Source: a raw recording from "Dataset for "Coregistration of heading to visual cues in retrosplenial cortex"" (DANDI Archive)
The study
The authors image calcium activity in posterior dysgranular retrosplenial cortex of awake, head-fixed mice inside a round, air-floated chamber with visual cues on its wall, and ask how the sense of heading relates to visual landmarks. Across the collection, heading is changed by a motor, by the mouse's paws or by turning the mouse, and either local excitatory neurons or incoming axons are imaged.

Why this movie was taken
It is one of many recordings in which a motor turns the chamber (wall and floor) around the mouse; this clip is from the first rotation block, lit according to the protocol. Female mouse SKKS089 (the session name also contains SKKS088). Excitatory neurons express GCaMP6s (Slc17a7-Cre transgenic), brighter when calcium rises with firing. One grey two-photon panel, 1.63 µm per pixel, about 780 µm across. 150 frames, 0 to 59.6 s, each averaging four raw frames (0.4 s at the paper's 10 frames/s; the file states about 20). Heading starts at 113° and changes by about 20° per second; full turns end at 18.1, 36.4 and 54.1 s. Cue positions were not recorded. Sideways motion was corrected, focus shifts remain; contrast is fixed, orientation arbitrary. The clip was not chosen for its content and may be uneventful.

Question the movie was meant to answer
Does fluorescence change in any cells during chamber rotation, where, and does any change relate to heading or recur across turns?

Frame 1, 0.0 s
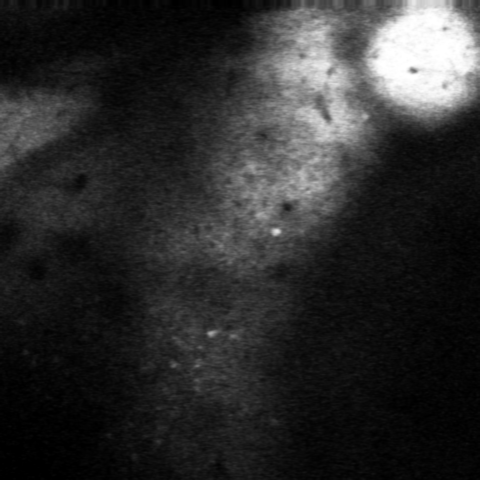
The tissue is dysgranular retrosplenial cortex, where excitatory neurons are known to combine visual landmark input with head-direction signals from the anterior thalamus. When these neurons fire, calcium enters and GCaMP6s brightens, then fades over a second or more, so at about 20° per second a response would be smeared over tens of degrees. Because the head is fixed, the turning chamber supplies moving cues and a floor sliding under the paws, without the vestibular signals of a real turn. A heading-tuned cell should brighten about once per turn, roughly every 18 s, at a similar heading.

At 113°, most GCaMP6s signal comes from a band of neuropil, the mesh of dendrites and axons, crossed by unlabelled blood vessels that appear as dark gaps. One compact body about 15 µm wide, probably a soma, stands out at the band's edge, with a few fainter bodies farther along in dimmer tissue. A single frame cannot separate firing from high resting fluorescence. The very bright round area is saturated and would hide activity; its small dark profiles suggest vascularised tissue, perhaps bulging or lying at another depth. The dark regions are probably shadowed or outside the focal plane, so their darkness does not mean silent neurons.

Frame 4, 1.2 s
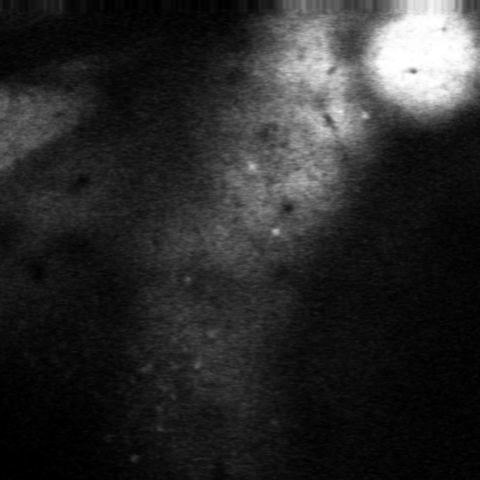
The brain probably shifted in depth as the chamber turned through roughly the first 24°, so the optical plane now cuts a slightly different slice of cortex. By 1.2 s the compact soma at the band's edge, brightest at 0.4 s, has dimmed sharply, and the brightest body in the dimmer tissue, also strongest at 0.4 s, has largely faded. Meanwhile, new small spots stand out within the neuropil band and farther along. Vessels contain no GCaMP6s, yet the elongated vessel gap in the band looks shorter and narrower and some dark profiles in the saturated tissue vanish, which firing cannot explain.

Calcium may still contribute: the dimmer-tissue body had already faded at 0.8 s, when the vessel looked much as before, so it could be clearing calcium after earlier firing. The mouse may have shifted posture as the floor moved, but its behaviour is not visible. None of these changes can yet be assigned to heading; recurrence on later turns, with the same vessel pattern, would be the test.

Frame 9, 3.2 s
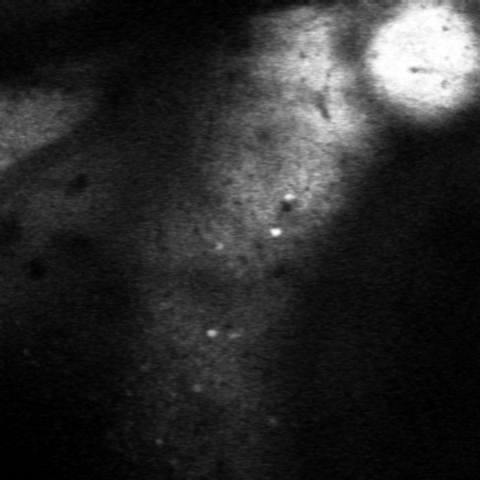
The imaging plane probably keeps moving up and down through the cortex, so most cells that brighten over these roughly 40° of rotation are coming back into focus. At 2.4 s the small spots in the neuropil band and the vessel gap look much as at 1.2 s; by 2.8 to 3.2 s those spots are gone, the gap is longer, and the brightest dimmer-tissue body, nearly lost at 2.4 s, is bright again. That reversal weakens the earlier idea that this body's fading was calcium clearing.

The compact soma at the band's edge may add some real activity. It recovers sharply at 1.6 s, and at 2.4 s is still brighter than at 1.2 s despite a similar vessel pattern, although a few micrometres of residual depth change could do the same to a 15 µm body. A second body appears beside the round vessel profile only at 3.2 s, too briefly to tell firing from focus. Heading tuning remains untested within this first turn.

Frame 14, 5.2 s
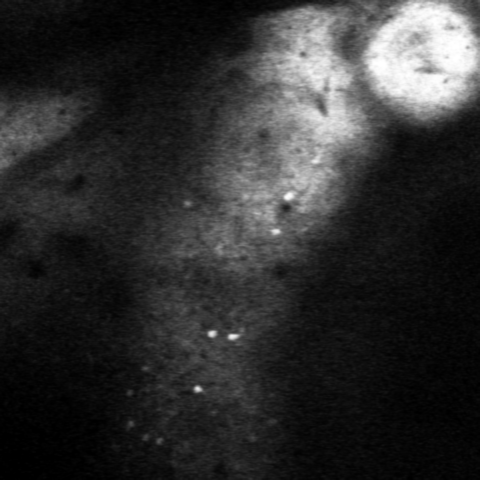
The cortex probably jerks in depth once, then settles at a level not sampled before, bringing a different set of neurons into focus. At 4.0 s the body beside the round vessel profile disappears, the dimmer-tissue bodies fade and the elongated vessel gap shortens; by 4.4 s much of this reverses. GCaMP6s cannot clear from several cells within 0.4 s, so this dip is not a pause in firing; a brief postural movement is a plausible cause.

From 4.4 to 5.2 s, the vessel-side body and two dimmer-tissue bodies grow brighter than at 3.2 s, and fainter ones join them. Calcium entry could contribute, but a side branch of the vessel gap and new dark profiles in the saturated tissue show that the plane has changed too. The compact soma ends dimmer, through defocus, calcium decay or both. About 104° into the first turn, no heading preference can be inferred.

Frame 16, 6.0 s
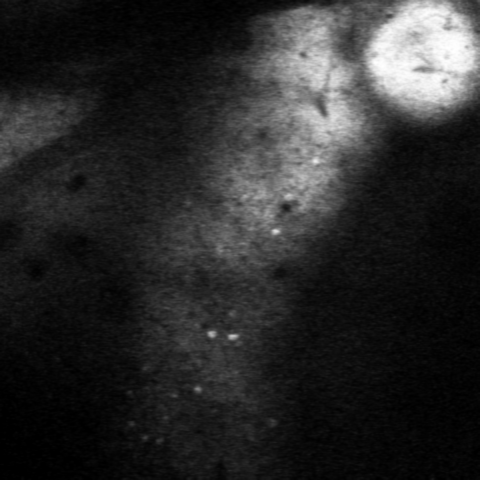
The cortex probably keeps creeping in depth, so the cells that came into focus by 5.2 s now leave it at different rates. The body beside the round vessel profile dims by 5.6 s and is nearly lost in the neuropil by 6.0 s. The lower dimmer-tissue body also fades strongly and the neighbouring pair partly, while the compact soma about 60 µm from the vessel-side body changes little. Over the same 0.8 s, the vessel gap's branches change and a new thin profile appears in the saturated tissue.

Calcium clearing may contribute, particularly before 5.6 s, when the vessels changed less. Yet GCaMP6s usually takes a second or more to fade, so near-complete loss of the vessel-side body favours defocus. A small body nearer the elongated vessel brightens at 5.6 s, then partly dims, too briefly to separate firing from focus. About 120° into the turn, the compact soma's steadiness likewise shows no heading preference.

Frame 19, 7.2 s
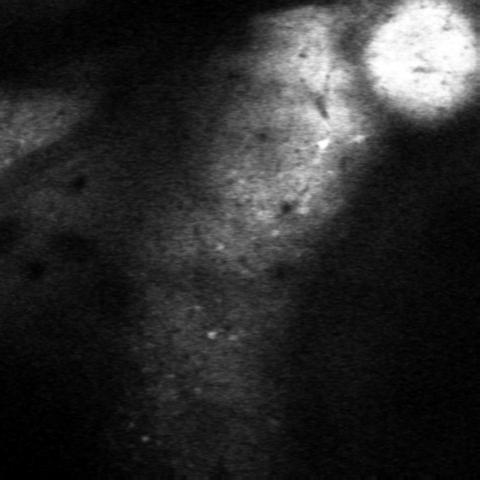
An excitatory neuron just beyond the tip of the elongated vessel probably starts firing. Its soma is absent at 6.0 s, clear at 6.4 s, similar at 6.8 s and bright by 7.2 s, when it is roughly triangular, about 20 µm wide, with thin processes that are probably dendrites. Calcium entering during a burst could light both soma and dendrites within one 0.4 s step, and the vessels keep nearly the same outline across that step, which makes firing the likelier cause here than for earlier changes.

Other cells change on their own schedules. A second bright body appears toward the saturated tissue between 6.8 and 7.2 s. The compact soma falls smoothly to a little over half its 6.0 s brightness without a jump, as expected when calcium clears from a cell that has stopped firing. One of the dimmer-tissue pair has faded steadily since 6.0 s while its neighbour persists. A slow residual drift in depth is still possible, because fine dark profiles in the band and saturated tissue continue to change. The triangular neuron brightens about 127° to 143° into the turn; reappearance about 18 s later, with matching vessels, would test for tuning.

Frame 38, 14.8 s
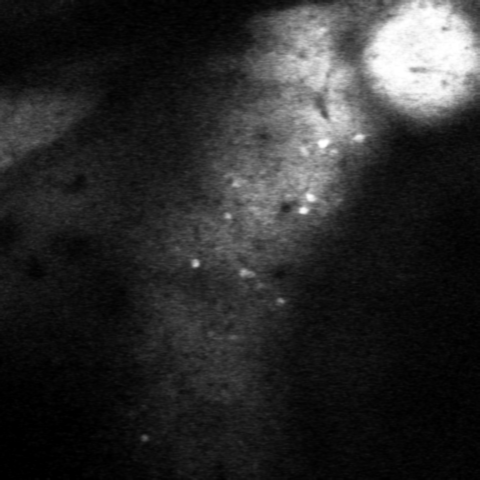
Excitatory neurons are now probably firing at different times, because the vessels change much less than before. From 8.4 s the elongated gap, round profile and main dark line in the saturated tissue stay nearly the same, although a small step near 11.2 s shows that shifts of a few micrometres continue.

The clearest candidate, a compact soma in the neuropil away from the elongated vessel, switches on at 10.8 s, before that step, is brightest at 12.4 s (about 247° into the turn) and loses half its signal over the next 2.4 s, a time course that fits a burst and calcium clearing. A neighbour about 55 µm away, on the side toward the elongated vessel, lights up at 12.0 s and peaks near 13.6 s, and bodies toward the dimmer tissue strengthen by 14.8 s. In the dimmer tissue itself, one of the pair and a deeper cell brighten briefly near 10.4 to 10.8 s. One cell beside the round vessel is bright by 8.8 s, an adjacent one only by 13.6 s. Several bodies dip together near 12.4 s, which suggests residual motion.

The triangular neuron stays bright across roughly 150° of rotation, suggesting sustained activity or high resting fluorescence; its centre is at the display limit, so smaller fluctuations would not show. The staggered peaks could reflect heading, but the first turn is unfinished.

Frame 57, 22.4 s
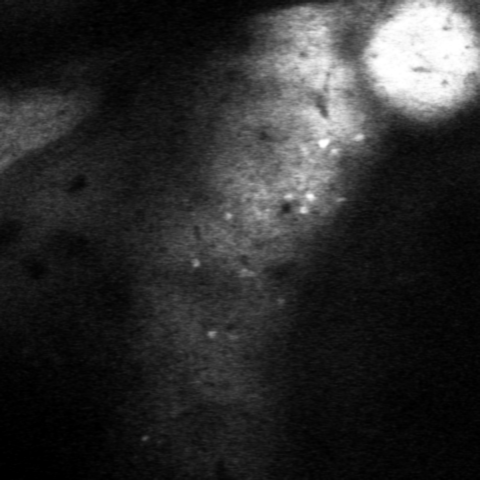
Neighbouring excitatory neurons probably change their firing independently as the first turn ends and the second begins. Of the pair beside the round vessel, the cell farther from the elongated vessel dims from about 17 s, to roughly half by 19.6 s, while its partner, about 25 µm away, stays bright. Bodies toward the dimmer tissue also fade over many seconds, yet one deeper in that tissue emerges at 17.2 s and is clear by 18.4 to 18.8 s, while a faint neighbour some 35 µm away barely changes. Such cell-by-cell differences over seconds favour calcium changes over a shared focus jump.

A small depth shift probably interrupts this near 19.6 to 20.4 s, when vessel and neuropil texture change briefly: the newly bright dimmer-tissue body drops by half or more and the fading vessel-side cell reaches a low, and both partly recover together at 20.8 s. At 22.4 s a new body also appears beside the round vessel.

The triangular neuron has now stayed bright through about 300° of rotation, although its centre is at the display limit, which argues against narrow heading tuning and favours sustained activity or high resting fluorescence. Early second-turn headings cannot be compared fairly with the first turn, when the plane was shifting, so recurrence remains untested.

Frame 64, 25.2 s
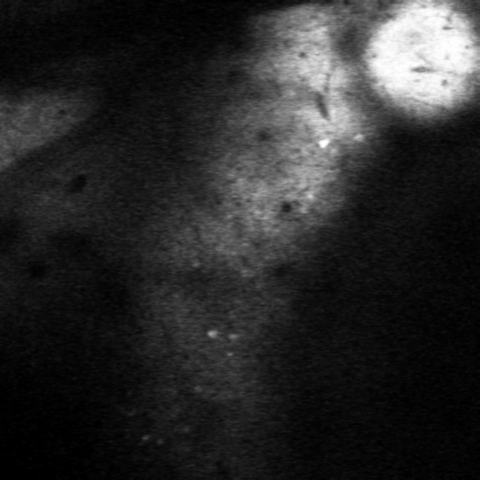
The cortex probably shifts in depth at 24.0 to 24.4 s, briefly, and the triangular neuron's brightness can now be attributed to firing with more confidence. The vessel gap and the dark profiles in the saturated tissue take on the outline they had in the first second and again at 3.2 to 3.6 s, when this neuron was invisible. Yet at 24.0 s it dims only slightly and then recovers, so its sudden appearance during the first turn is unlikely to have been focus alone. Small bodies flash up deep in the dimmer tissue during the shift, and by 25.2 s the vessels have regained their usual outline.

Calcium is probably falling in cells beside the round vessel. The most recently appeared body is lost by 23.6 s, the cell farther from the elongated vessel fades between 22.8 and 24.4 s, and the third stays bright through the shift, then halves between 24.4 and 25.2 s, after the vessels have recovered. The triangular neuron's small neighbour also weakens, while the once-faint partner in the dimmer tissue brightens from 24.4 s.

Signal beside this vessel also fell at about 120° into the first turn, and now falls at roughly 95° to 140°, but only one of the three cells is the one that faded then. Heading tuning is therefore a weak explanation for the group as a whole.

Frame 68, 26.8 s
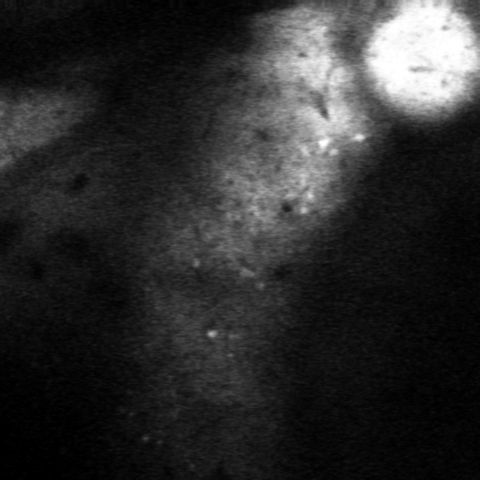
Several excitatory neurons brighten a little while the tissue stays nearly still, so modest firing is at least as likely as a depth change. The vessels have returned to their usual outline after the jerk at 24.0 s and change little over this interval. At 25.6 s the triangular neuron's small neighbour and the body beside the round vessel, farther from the elongated vessel, recover in the same step. Nearly simultaneous bursts could do this, and so could a shift of a micrometre or two, too small to alter the vessels.

The body between the triangular neuron and the saturated tissue strengthens gradually and is brightest at 26.8 s, near 170° into the turn. It has been bright since about 143° into the first turn and stayed so for the rest of it, so this late strengthening does not mark one heading. In the dimmer tissue, the recently brightened partner fades by 26.4 s while its neighbour about 35 µm away persists. A difference between neighbours over less than a second could be calcium clearing, or two somata lying at different depths.

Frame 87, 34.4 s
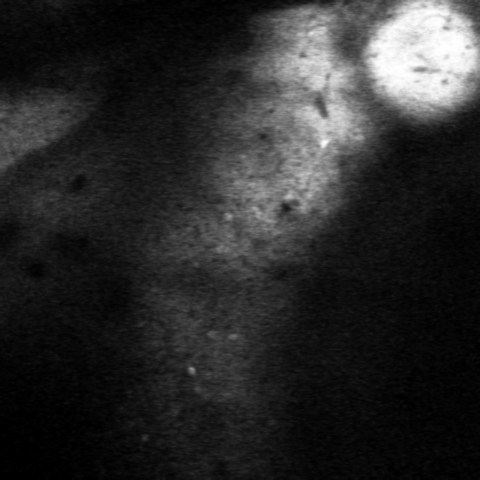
One excitatory neuron now responds at the same chamber angle as on the first turn. The compact soma away from the elongated vessel emerges by 28.8 s, is brightest at 29.6 to 30.4 s, then fades through 34.4 s, like a burst followed by slow calcium clearing. It lies exactly where the first-turn soma lay, and the two peaks fall about 247° and 238° into their turns.

The order among its neighbours does not recur. The cell about 55 µm toward the elongated vessel, which followed it at 13.6 s, stays dark, while a different cell at a similar distance on the opposite side, at the border with the dimmer tissue, brightens from 30.4 s and peaks near 31.2 s.

Other cells fire elsewhere. One at the edge of the dimmer tissue flashes at 30.0 to 30.4 s, the compact soma near the round vessel returns faintly, and a deeper body emerges by 33.2 s. Vessels shift briefly at 30.8 s, when the responding soma dims before partly recovering, so this motion interrupts its response and does not create it. Two turns still cannot separate heading from visual cues, posture or other input linked to chamber angle. The body toward the saturated tissue fades slowly while the triangular neuron stays bright.

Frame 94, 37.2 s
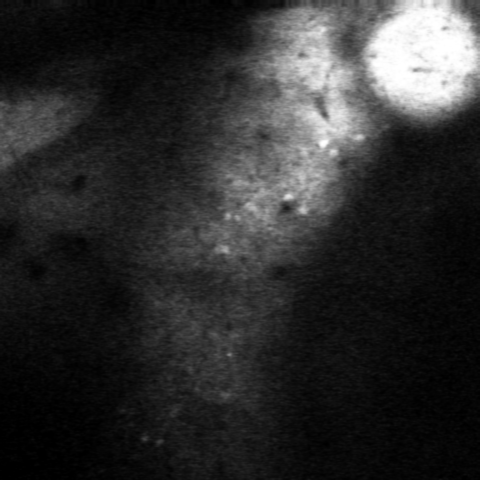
Several excitatory neurons in the neuropil band brighten close together as the second turn ends and the third begins, probably through calcium entry, since vessels and neuropil texture stay steady. Two bodies flanking the round vessel rise over about a second and are clear by 36.4 to 36.8 s, and the cell at the border with the dimmer tissue strengthens from 35.6 s. A small body appears beside the soma that responded on both turns, and the triangular neuron's small neighbour slowly recovers. Such near-synchrony could follow a common visual, arousal or movement-related input; a depth change too small to alter the vessels cannot be excluded.

The dimmer tissue behaves differently: one bright body fades between 34.4 and 36.0 s, slowly enough for calcium clearing, and the pair nearby weakens, while a small spot appears and the deeper body gains a companion about 25 µm away at 36.4 s.

The body toward the saturated tissue only fluctuates around its dimmer level, so it gives no sign of preferring one heading. The soma that peaked near 240° keeps a weak signal through the turn boundary.

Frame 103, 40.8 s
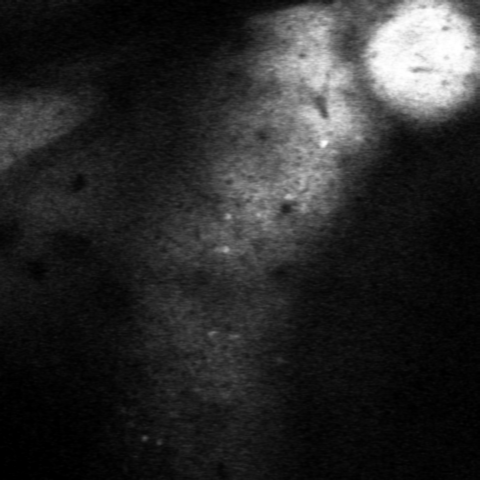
An excitatory neuron at the border with the dimmer tissue probably fires a burst early in the third turn. It jumps within 0.4 s to a peak at 38.8 s, about 52° into the turn, then loses half its signal by 40.8 s. A fast rise and slow fall fit calcium entry and clearing, and the vessels stay nearly unchanged. The compact soma about 55 µm away, the one that peaked near 240° on both earlier turns, brightens in the same step, to about half its earlier peak, and holds until 40.4 s. It can therefore be active well away from 240°, though more weakly. The border neuron was its neighbour on the second turn only, at about 262°, and was dark throughout the first, so its present peak does not support a single preferred heading.

Elsewhere, signal declines. The triangular neuron's small neighbour fades by 39.2 s, one vessel-side body is nearly lost between 39.2 and 40.8 s and its partner dims at the end, while the triangular neuron stays bright. Vessel-side signal also fell around 95° to 140° on previous turns, so this drop near 60° to 90° is only a loose recurrence. In the dimmer tissue, one spot gives way to a faint pair, while two deeper bodies persist.

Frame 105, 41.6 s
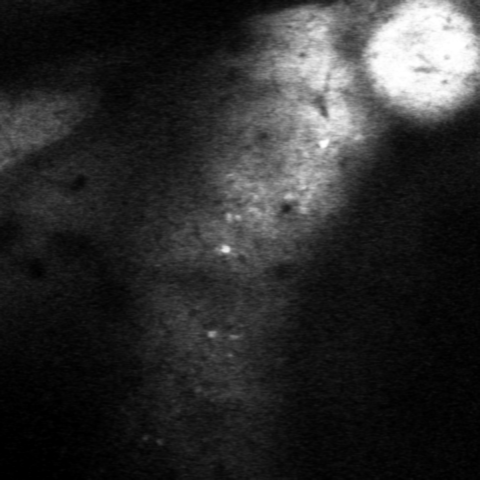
Excitatory neurons in two places probably fire again near 110° into the third turn. Between 41.2 and 41.6 s the border neuron nearly doubles its signal, exceeding its earlier peak, and one of the dimmer-tissue pair, faint at 41.2 s, triples. A smaller body beside the soma that peaked near 240° on earlier turns also brightens, so two bodies appear side by side there. A burst can raise GCaMP6s this fast.

The vessels, the saturated tissue and the surrounding neuropil texture keep the same pattern across the step, so a jerk in depth like the one at 24.0 s is not evident, although a much smaller shift could still add to the change. The border neuron had been fading since 38.8 s, so this looks like a second burst on top of incomplete calcium clearing. Its two rises so far in this turn, near 52° and 110°, show no single preferred heading. The body toward the saturated tissue strengthens slightly, the deepest pair dims a little, and the triangular neuron stays bright.

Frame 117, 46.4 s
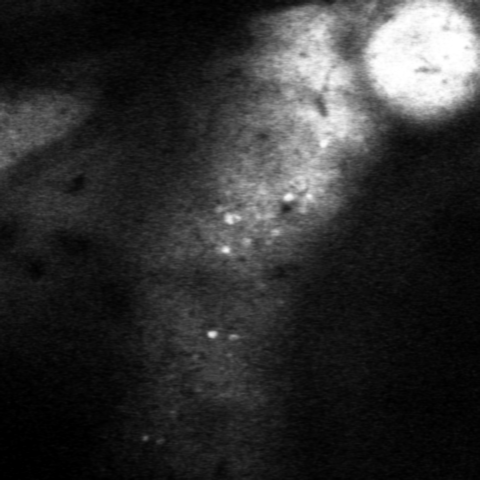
Several excitatory neurons brighten between the round vessel and the dimmer tissue, probably through staggered calcium entry. One of the dimmer-tissue pair jumps at 42.4 s and stays bright, so the rise at 41.6 s was the start of a sustained response. The vessel-side body, nearly lost at 42.4 s, is clear by 43.2 s and stays bright. The compact soma about 55 µm from the border neuron is dark at 44.4 s, emerges at 44.8 s and is still rising at 46.4 s, beside a fainter body that was already present; the compact soma near the round vessel reappears at the same time. Such staggering, with little change in the main vessels, favours firing.

At 46.4 s the vessel-side partner and another small body toward the dimmer tissue appear as the border neuron starts to dim, so a small change of plane may have begun. A faint ring beside the round vessel is probably a soma cut through its GCaMP6s-poor nucleus.

The border neuron stays bright from roughly 110° to 200°, so its activity is not a single brief burst. The soma that peaked near 240° on both earlier turns starts to rise near 175°, earlier than its onsets near 215°, but it has not yet peaked at about 205°, so its recurrence is still open.

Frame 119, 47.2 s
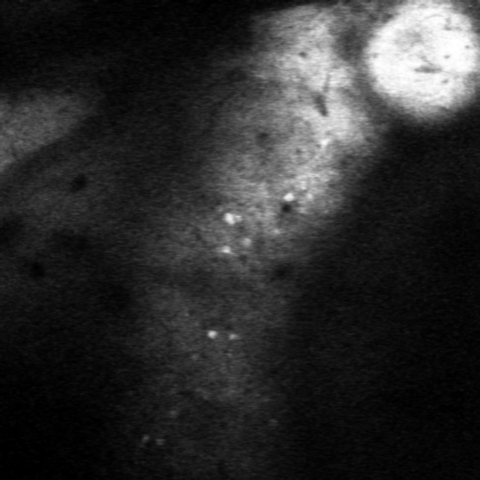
The soma that peaked near 240° on both earlier turns keeps brightening between about 205° and 220° into the third turn, while the cortex probably shifts slightly in depth. The soma gains signal at 46.8 s and holds it at 47.2 s, and the small body beside it persists. Over the same frames a shaded patch and fine dark profiles emerge in the saturated tissue, so part of what changes elsewhere is a matter of focus.

The ring-shaped soma near the round vessel is lost by 46.8 s, and the vessel-side partner dims at the same step. Loss within 0.4 s is faster than GCaMP6s usually clears, so the ring's brief appearance at 46.4 s was probably mainly a focus effect. The border neuron dims more gradually through 47.2 s, and the triangular neuron is clearly weaker. Either could be falling calcium, but their decline together with the changing vessel profiles favours defocus. The small body that appeared toward the dimmer tissue at 46.4 s, the main vessel-side body and the brighter of the dimmer-tissue pair stay bright, so either they extend through the shift or their calcium remains high.

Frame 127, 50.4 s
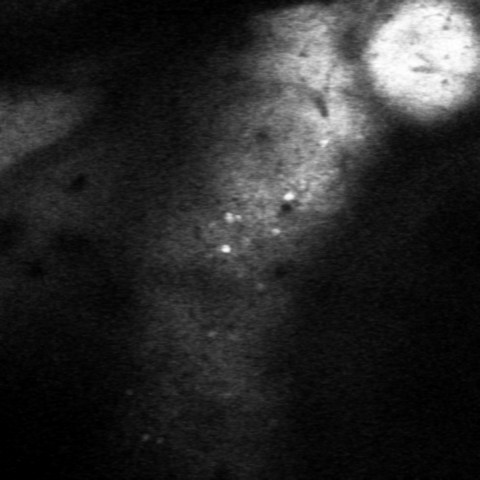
The same excitatory neuron has now peaked near the same chamber angle on all three turns. The soma about 55 µm from the border neuron is brightest at 47.6 to 48.4 s, about 230° to 245° into the turn, then declines through 50.4 s; it peaked near 247° and 238° before. It lies within about 2 µm of its earlier position, but looks slightly elongated, so an overlapping neighbour may contribute. The vessels look much alike at the three peaks and in the dark periods before them, so focus alone does not explain the recurrence.

The border neuron is not part of that pattern. Its rebound by 48.0 s, near 240°, comes in the step in which the vessels regain their usual outline, and afterwards it simply stays as bright as it had been from 41.6 to 46.0 s, so the dip was probably defocus.

The vessel-side partner flashes up at 48.0 to 48.4 s. A small body toward the dimmer tissue fades over about 2 s, and one of the dimmer-tissue pair over about 3 s, both slow enough for calcium clearing. The compact soma near the round vessel strengthens, and the deepest pair persists. Heading, a cue in view or a repeated movement could each drive the recurring response.

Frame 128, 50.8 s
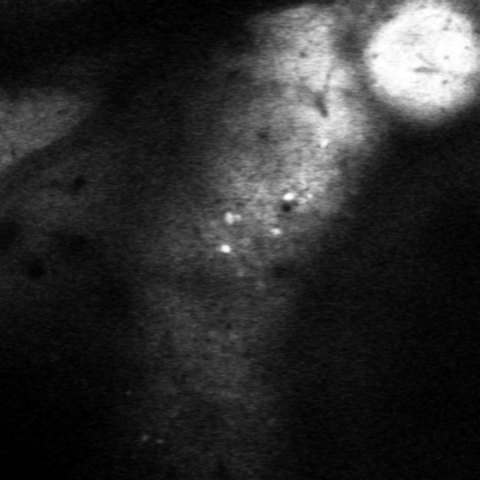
The system changes little over this 0.4 s, near 290° into the third turn. The border neuron, the main vessel-side neuron and the compact soma across the round vessel keep about the same brightness, as expected if their calcium is sustained and GCaMP6s clears over a second or more. The soma that peaked near 240° remains at about two thirds of its peak, still in its slow decline.

The dimmer-tissue pair is faint; the member that was bright until 47.2 s has faded a little further, continuing a decline over several seconds that suits calcium clearing better than a sudden loss of focus. A small body about 35 µm from the main vessel-side neuron becomes slightly clearer. The vessel branch looks a little sharper, but vessel and neuropil patterns do not change more than they do between ordinary successive frames, and the triangular neuron, already weakened, is unchanged. With no clear onset or loss here, this step adds nothing for or against heading tuning.

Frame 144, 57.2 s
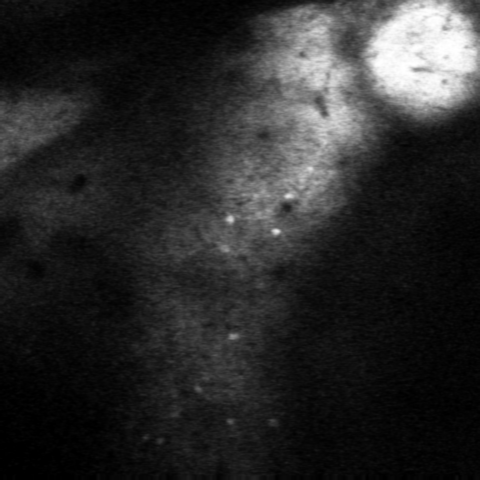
The border neuron's long activity probably ends as the fourth turn starts, its calcium clearing over seconds. It stays bright through 54.0 s, about 358° into the third turn, then fades to about a third by 57.2 s. It was bright for most of that turn, so it shows no narrow heading tuning, and its brightening near 52° has not recurred. The soma about 55 µm away holds its moderate level until 56.0 s before fading, so the two diverge.

The compact soma across the round vessel probably fires a new burst: it jumps at 54.8 s to its brightest since the first seconds, then declines smoothly through 57.2 s. The cortex probably moves in depth at 54.4 s and again, in the opposite sense, at 55.6 s, when the vessel profiles change. That could have helped the jump, but it cannot explain a signal that stays high through both shifts.

The triangular neuron weakens steadily from 54.8 s and is almost lost at 57.2 s. Its fade continues after the vessels have recovered, which favours falling calcium, with some defocus possible. The main vessel-side body dips at 55.2 to 56.0 s, recovers, then dips again at 57.2 s. In the dimmer tissue two bodies brighten together at 56.4 s.

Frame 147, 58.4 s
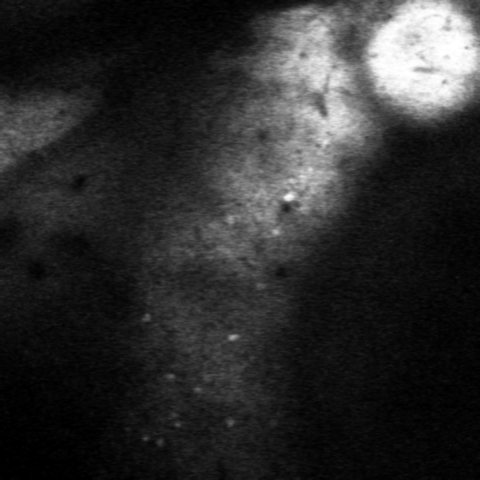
The cell touching the round vessel probably fires near 80° into the fourth turn. It brightens at 58.0 s and again at 58.4 s, while the vessels and most other bodies change little, so no depth shift is needed to explain it. This cell dimmed at a similar angle on the third turn, which further weakens any link between its signal and heading.

In the dimmer tissue a body not seen before emerges at 58.0 s at its outer edge and grows by 58.4 s, and a few smaller ones become visible, while another that had been bright fades slowly. A weak spot returns where the triangular neuron lay. Newly active cells are plausible, though a local change of focus in this dim, noisy region would be hard to see in the vessels.

The compact soma about 60 µm from the vessel-side cell continues the smooth decline it began after 55.6 s, as expected for calcium clearing after a burst. The soma near the border neuron drops more abruptly at 57.6 s, to its level between earlier responses. The deepest pair persists.

